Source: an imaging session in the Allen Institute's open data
# Running moves the eye, and the eye helps choose the cells: deep visual cortex in a passively watching mouse

When this mouse started to run, the same photograph began to excite a partly different set of neurons in her primary visual cortex. Half of the picture-driven cells at least doubled their response, while a quarter lost half of theirs or more. It is tempting to see two kinds of neuron, one for moving and one for resting.

The cells in fact formed a continuum, and about half of the variation along it has a simpler cause. While running, she held her eye roughly 7 degrees to the side of its resting position, and these neurons were sensitive to shifts of a few degrees. Running therefore did two things at once. It slid the picture across the retina, which changed the cells that answered, and it nearly doubled the response to a given view. In the population average, the first effect hid much of the second.

## The circuit and the experiment

The recording follows 145 excitatory neurons 375 µm below the surface of primary visual cortex, probably in upper layer 5 near its border with layer 4. Layer 5 combines input from the thalamus and the layers above, and sends the result to other cortical areas and to subcortical targets. The cells made GCaMP6f, a protein that brightens when they fire, and were imaged 31 times a second in one plane for the Allen Brain Observatory.

The mouse, a 136-day-old female, was head-fixed on a disc on which she could run. She had learned to lick for water when a flashed picture changed, but on this day the spout was withdrawn. The eight photographs were not her training set, and this was only her third session with them. A picture appeared for 250 ms every 750 ms, typically about a dozen times, before another replaced it. The hour held 350 changes and 178 omitted flashes. Grey screen came before and after, and a short film closed the session.

"Response" below means firing inferred from the fluorescence. That measure favours bursts, so I also give fluorescence figures where the difference matters. Eye angles rest on an assumed eye size and camera scale. Comparisons between them are sound, but the absolute degrees are approximate.

The basic picture responses were ordinary. Eighty-two cells (57%) were reliably driven, 41 of them by just one of the eight pictures; counting weak rises in fluorescence brings the total to about 120. The typical cell reached half its peak fluorescence about 150 ms after onset. Many of the 63 cells without reliable firing probably lacked the right stimulus, since 39 of them followed the film reliably. The findings below concern the 82 driven cells and their preferred pictures unless stated otherwise.

## What the eye and the legs each contribute

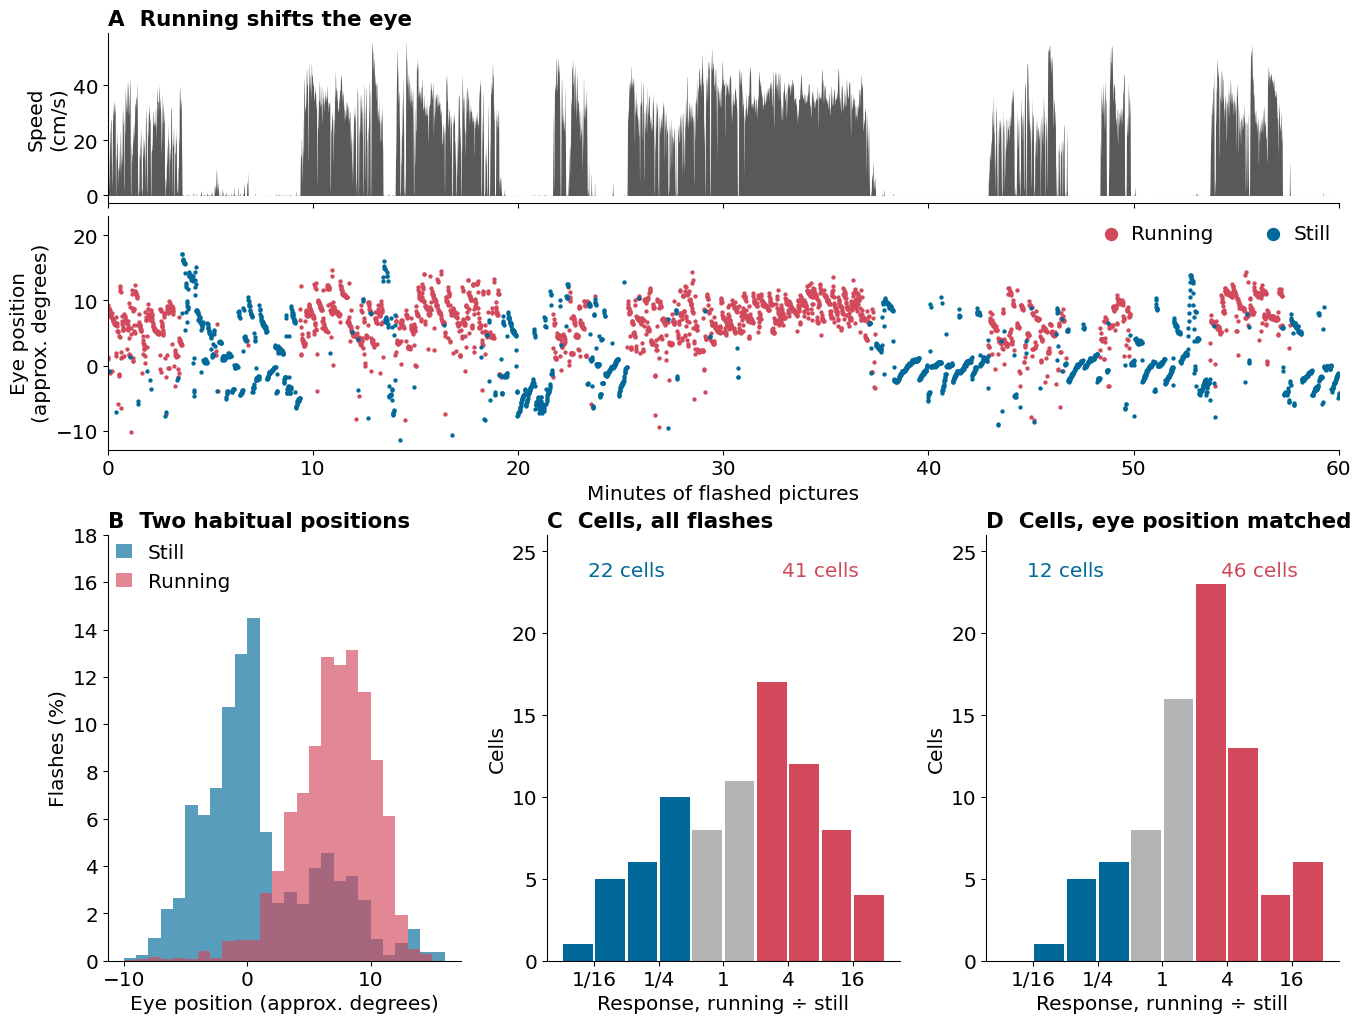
**1. During running, some cells strengthen and others weaken.** The mouse alternated between long runs and long rests throughout the hour (panel A). She ran during 54% of flashes, at a median of 32 cm/s, and was still during 42%. Forty-one cells responded at least twice as strongly during running, and 22 at least twice as strongly at rest (panel C). The other 19 lay between, with no gap dividing the groups. Although the median cell roughly doubled its response, gains and losses partly cancelled, leaving the population average just 1.3 times larger during running.

Her eye changed with her legs. The pupil was a third wider during running, and its horizontal position moved by about 7 degrees, or 7% of the width of the eye opening (panel B). The offset was present in both halves of the hour. She also made 781 saccades, quick jumps of the eye with a median size of about 6 degrees, at 16 a minute while running and 6 a minute at rest. These jumps sometimes put a resting eye in the running position, or the reverse, which allows the two influences to be separated.

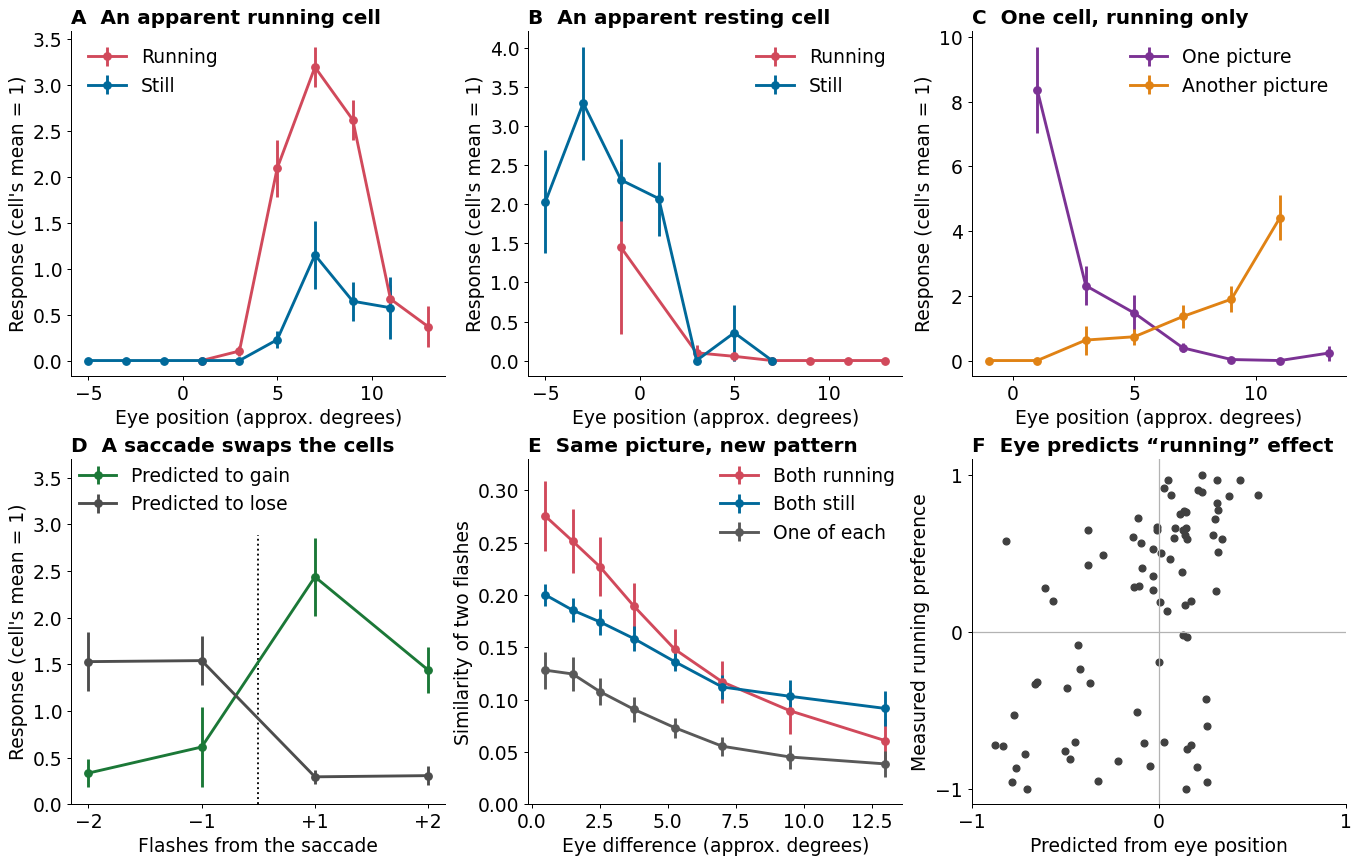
**2. A few degrees of eye position change which cells answer.** Even within running, at least 43 of the 82 cells depended on where the eye pointed (60 by fluorescence). Eight varied with running speed, but none did once eye position was allowed for. None depended on displacement of the brain, and none on pupil size (eight by fluorescence). Some cells answered only within a window about 6 degrees wide (panel A). Others that seemed to prefer rest simply needed the eye near its resting position (panel B).

The switch was immediate. Across 64 saccades made during steady running, with the picture unchanged, cells predicted from other trials to favour the new position rose from 0.6 to 2.4 times their average response on the very next flash. Cells favouring the old position fell from 1.5 to 0.3 (panel D). Speed and pupil size barely changed across those flashes.

The whole pattern of activity shifted accordingly. During running, two flashes of one picture evoked patterns that correlated at 0.28 when the eye positions agreed within a degree, and at 0.12 when they differed by 6 to 8 degrees (panel E). All eight pictures showed this fall. On held-out trials, eye position explained 8% of the average cell's flash-to-flash variance, against 4% for running or for pupil size. In fluorescence the figures were 18% against 12%.

The probable mechanism is optical. Each neuron looks at a patch of retina, and turning the eye brings a different part of the photograph onto that patch. A rival would be an internal eye-position signal that turns each cell up or down whatever it sees, but the cells argue against it. Among 41 cells driven by several pictures, the dependence on eye position repeated well for the same picture (correlation 0.52) and did not carry over to another picture (0.02). One cell could prefer opposite eye positions for two photographs (panel C). On the grey screen, where activity was low, only two cells depended on eye position between saccades (six by fluorescence).

**3. Beneath the eye's effect lies a real gain from running.** A cell's eye-position preference, measured only during running, predicted whether it would look like a running cell or a resting cell (correlations of 0.51 and 0.63 in two halves of the data; panel F shows the first). Matching horizontal eye position between states removed about half of the repeatable variation among cells in their preference for running. The number of resting cells fell from 22 to 12, and the average boost from running rose from 1.3 to 1.9 times (95% interval 1.6 to 2.4; first figure, panel D). Fluorescence gave 1.8. Sixty-two of the 82 cells then responded more during running.

The eye does not explain everything. A dozen cells still preferred rest, about half of them consistently across separate sets of trials. Patterns from different states remained less alike (0.13) than patterns from within rest (0.20) or within running (0.28), even at matched eye positions. A smaller vertical shift of the eye may account for some of that remainder.

State also mattered more than eye position for how clearly the cells named the picture. A linear readout of all 145 cells, trained on running trials, identified the picture from a single held-out flash 89% of the time, where chance is 12.5%. It still reached 83% when the running mouse's eye was near the resting position. At rest it managed 53%, and even a readout trained at rest reached only 64%. Enough cells evidently tolerate a shift to preserve the picture's identity, provided that they are firing strongly.

Larger visual responses during locomotion are well established (Niell and Stryker, 2010). One proposed route runs through VIP interneurons, which inhibit other inhibitory cells, although simple disinhibition does not fit all the evidence (Pakan and colleagues, 2016). This session cannot separate running from the arousal and wider pupil that came with it.

## What the last few seconds contribute

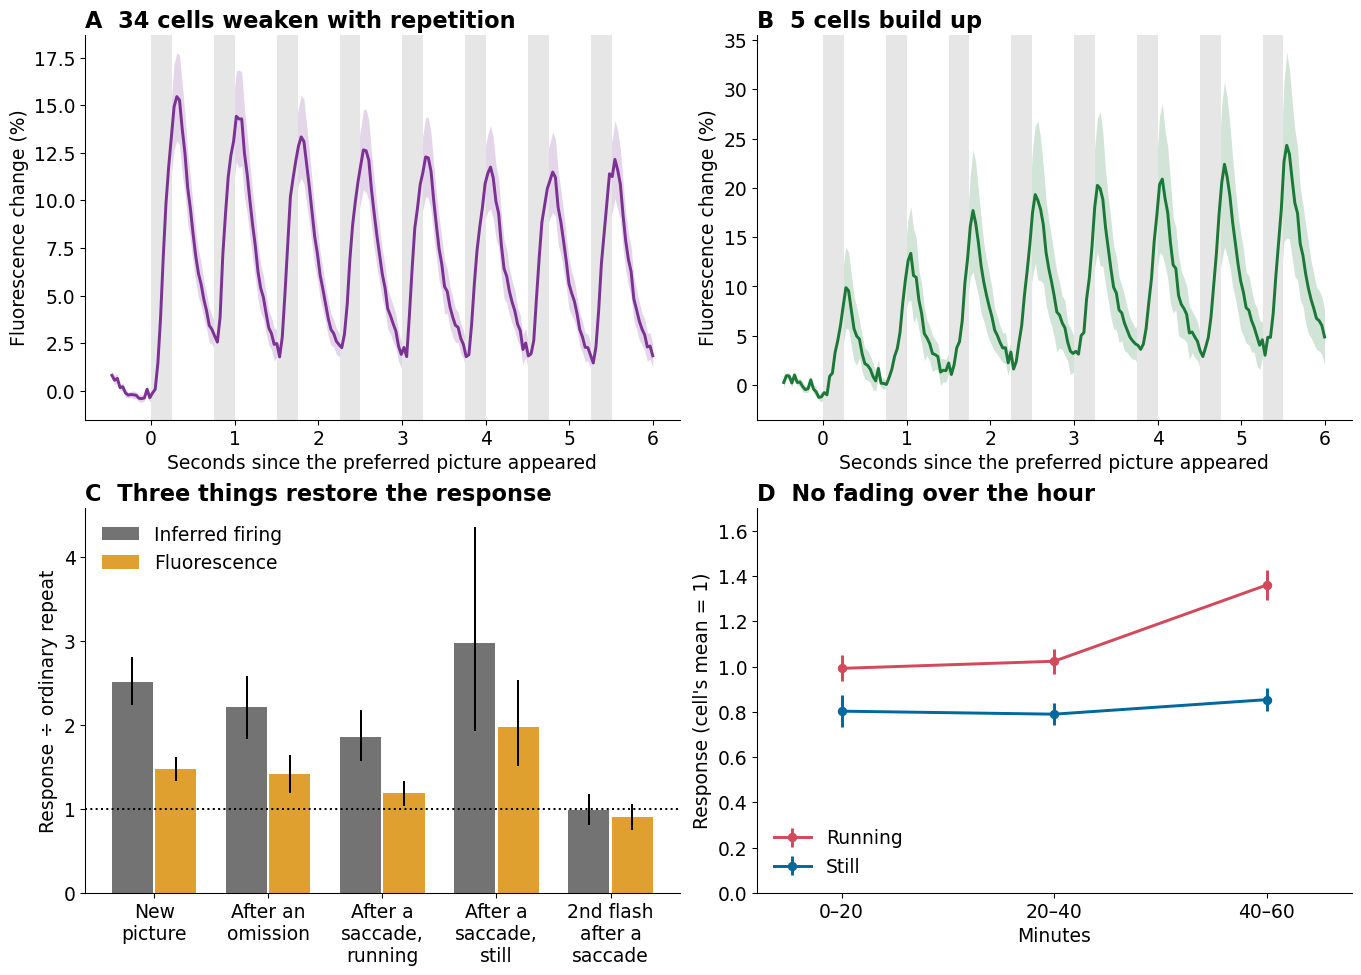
**4. Adaptation is brief, and responses rebound after a new picture, a pause or a saccade.** At comparable eye position and running state, the first flash of a new picture evoked 2.5 times the response to a late repeat (1.5 times in fluorescence, and as little as 1.2 with a more cautious treatment of glow left from the previous flash). Most of that advantage had gone by the second flash. It was similar during running and rest in inferred firing, somewhat larger at rest in fluorescence, and it needed no reward.

The picture did not have to change for the response to return (panel C). After one omitted flash, which lengthened the grey gap from 0.5 to 1.25 seconds, the same picture evoked 2.2 times the usual response. After a saccade of more than 3 degrees it evoked 2.1 times the response expected at the new eye position (95% interval 1.8 to 2.4). That boost was 3.0 times at rest and 1.9 during running (2.0 and only 1.2 in fluorescence), and one flash later it was gone. Saccades at rest tended to come with a widening pupil, so a burst of arousal may add to their effect. The surrounding neuropil, the mesh of axons and dendrites between cell bodies, doubled its response to a new picture but gained only about a quarter after an omission or a saccade.

Older history left little trace. A cell's response to a new picture did not depend reliably on whether the previous picture had also driven it. A picture last seen under 20 seconds earlier evoked 0.81 times the response to one absent for over a minute, a difference within the noise.

These facts fit input synapses that weaken with use and recover in about a second. A model built on such depression reproduces neural and behavioural features of this task (Hu and colleagues, 2021). A saccade would then act by moving the picture onto rested inputs. However, mouse visual cortex also receives a non-visual saccade signal from the pulvinar nucleus of the thalamus (Miura and Scanziani, 2022), and a brief rise in excitability could contribute. Saccades on the grey screen added only about a tenth of a preferred-picture response here, too little to explain the boost by simple addition. Against a pure rested-input account, the boost was not confined to cells newly favoured by the eye's position. Either way, the size of this population's response is an ambiguous sign that the world has changed, especially at rest, when a saccade is followed by much the same surge.

**5. A few cells build up with repetition.** Sixty-six cells responded more to the first flash than to later ones, 34 of them significantly (panel A; grey bands mark flashes). Five did significantly the opposite (panel B; eight by fluorescence). About two would be expected by chance, but the build-up recurred on trials not used to pick the cells. On those trials the first response was about half of the eventual level, and most of the rise had come by the third flash, 1.5 seconds later.

The direction of adaptation was a stable trait of a cell and its preferred picture, correlating at 0.60 between separate sets of trials. It was unrelated to the cell's preference for running. The population thus carries a widespread signal that a picture has just arrived and, in a few cells, a slower one that it has stayed.

In layer 2/3, pyramidal cells likewise divide into depressing and sensitizing types, according to their balance of input from parvalbumin and somatostatin interneurons (Heintz and colleagues, 2022). My guess is that the building cells here are held down by inhibition recruited by the strong first flash, and emerge as their neighbours adapt.

## The hour, the map and the gaps

**6. The responses did not wear out, and neighbours were no more alike than distant cells.** Relatively new pictures, shown nearly 600 times each without reward, might be expected to lose their effect. They did not (panel D above). The response to a change in the last 20 minutes was 1.01 times that in the first 20. Responses at rest were flat. Responses during running grew by about a third, although the cells' summed firing to all eight pictures grew by only 10%. Rising arousal or slow drift of the tissue could contribute, but the pupil does not settle the matter, since it widened by about 17% in both states. Any rapid loss of novelty may already have happened in the two earlier sessions.

The pattern for each picture also held up. During running, at matched eye position, its similarity fell only from 0.30 for flashes under two minutes apart to 0.23 for flashes 40 to 60 minutes apart. One ordinary saccade changed the pattern more than most of an hour did.

Picture preferences were intermingled across the field. Their correlation was −0.02 for cells 15 to 50 µm apart and 0.04 for cells 300 to 500 µm apart, with no reliable trend. Shared flash-to-flash fluctuations were slightly stronger between neighbours (0.03 against 0.02), but this all but vanished in fluorescence with the neuropil more fully removed. A shared taste in eye position mattered more. Cells driven by the same picture fluctuated together at 0.11 if they favoured similar eye positions, and at 0.01 if they favoured opposite ones. Allowing for the eye removed about half of that gap. Some of what looks like coupling between these neurons is therefore a common view of a shifting image.

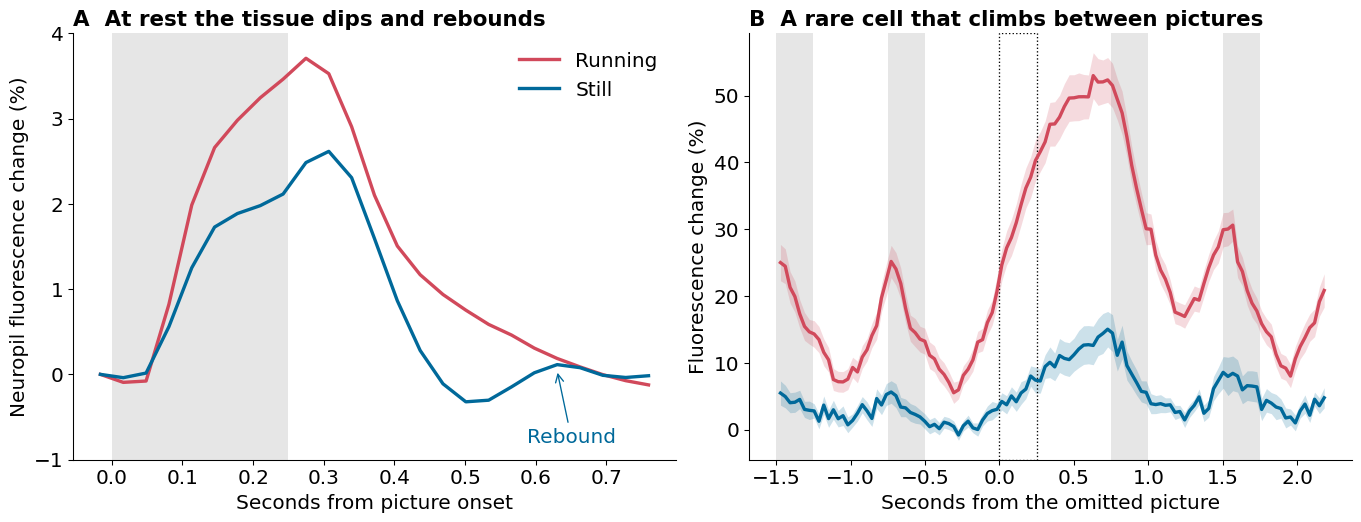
**7. The grey gaps hold a rebound at rest and a few climbing cells during running.** During running, the neuropil signal decayed smoothly after each flash. At rest it fell faster, reached a trough 0.5 seconds after picture onset and rose again to a small peak near 0.63 seconds (panel A). The rebound was about a sixth the size of the main response. It appeared after seven of the eight pictures and was clear mainly in the four rests of the second half-hour. Among cell bodies, five cells supplied most of the late rise. Mouse visual cortex is known to produce slow oscillations of a few cycles per second after visual stimuli. The dip and rebound may be one cycle of such a rhythm, but that is a guess, and no clear second peak followed when the next flash was omitted.

Omitted pictures drew almost nothing from the population. Only two of the 145 cells reliably increased their firing (six by fluorescence). The strongest, which no picture drove, was striking (panel B). During running it began to climb in every grey gap, on average, and was knocked down by each picture. When a picture failed to come it kept climbing, to about 50% above baseline, against 15% at rest.

This resembles the ramping of VIP interneurons among familiar pictures, a pattern reported to be rare in excitatory cells (Garrett and colleagues, 2020). It need not signal a broken expectation. The cell was also active through the five minutes of plain grey after the pictures, when the mouse was mostly running and no flash was due, and nearly silent during the film. The simplest reading is a neuron excited by running and inhibited by visual pattern, which an omission merely leaves uninhibited for longer.

## What this session shows

These results come from one plane in one mouse. Her habit of shifting her eye when she runs may be her own, and nothing was manipulated, so the synaptic and inhibitory mechanisms above remain proposals.

Within those limits, the response of a deep excitatory cell depended on three separable things. The position of the eye, probably by placing the picture on the retina, shaped which cells could answer. The preceding second set how fresh their response was, and running, with its arousal, scaled it by about two on average. An observer who knew only the picture and the running speed would have credited the eye's work to the brain's state, and would have counted nearly twice as many cells suppressed by running.

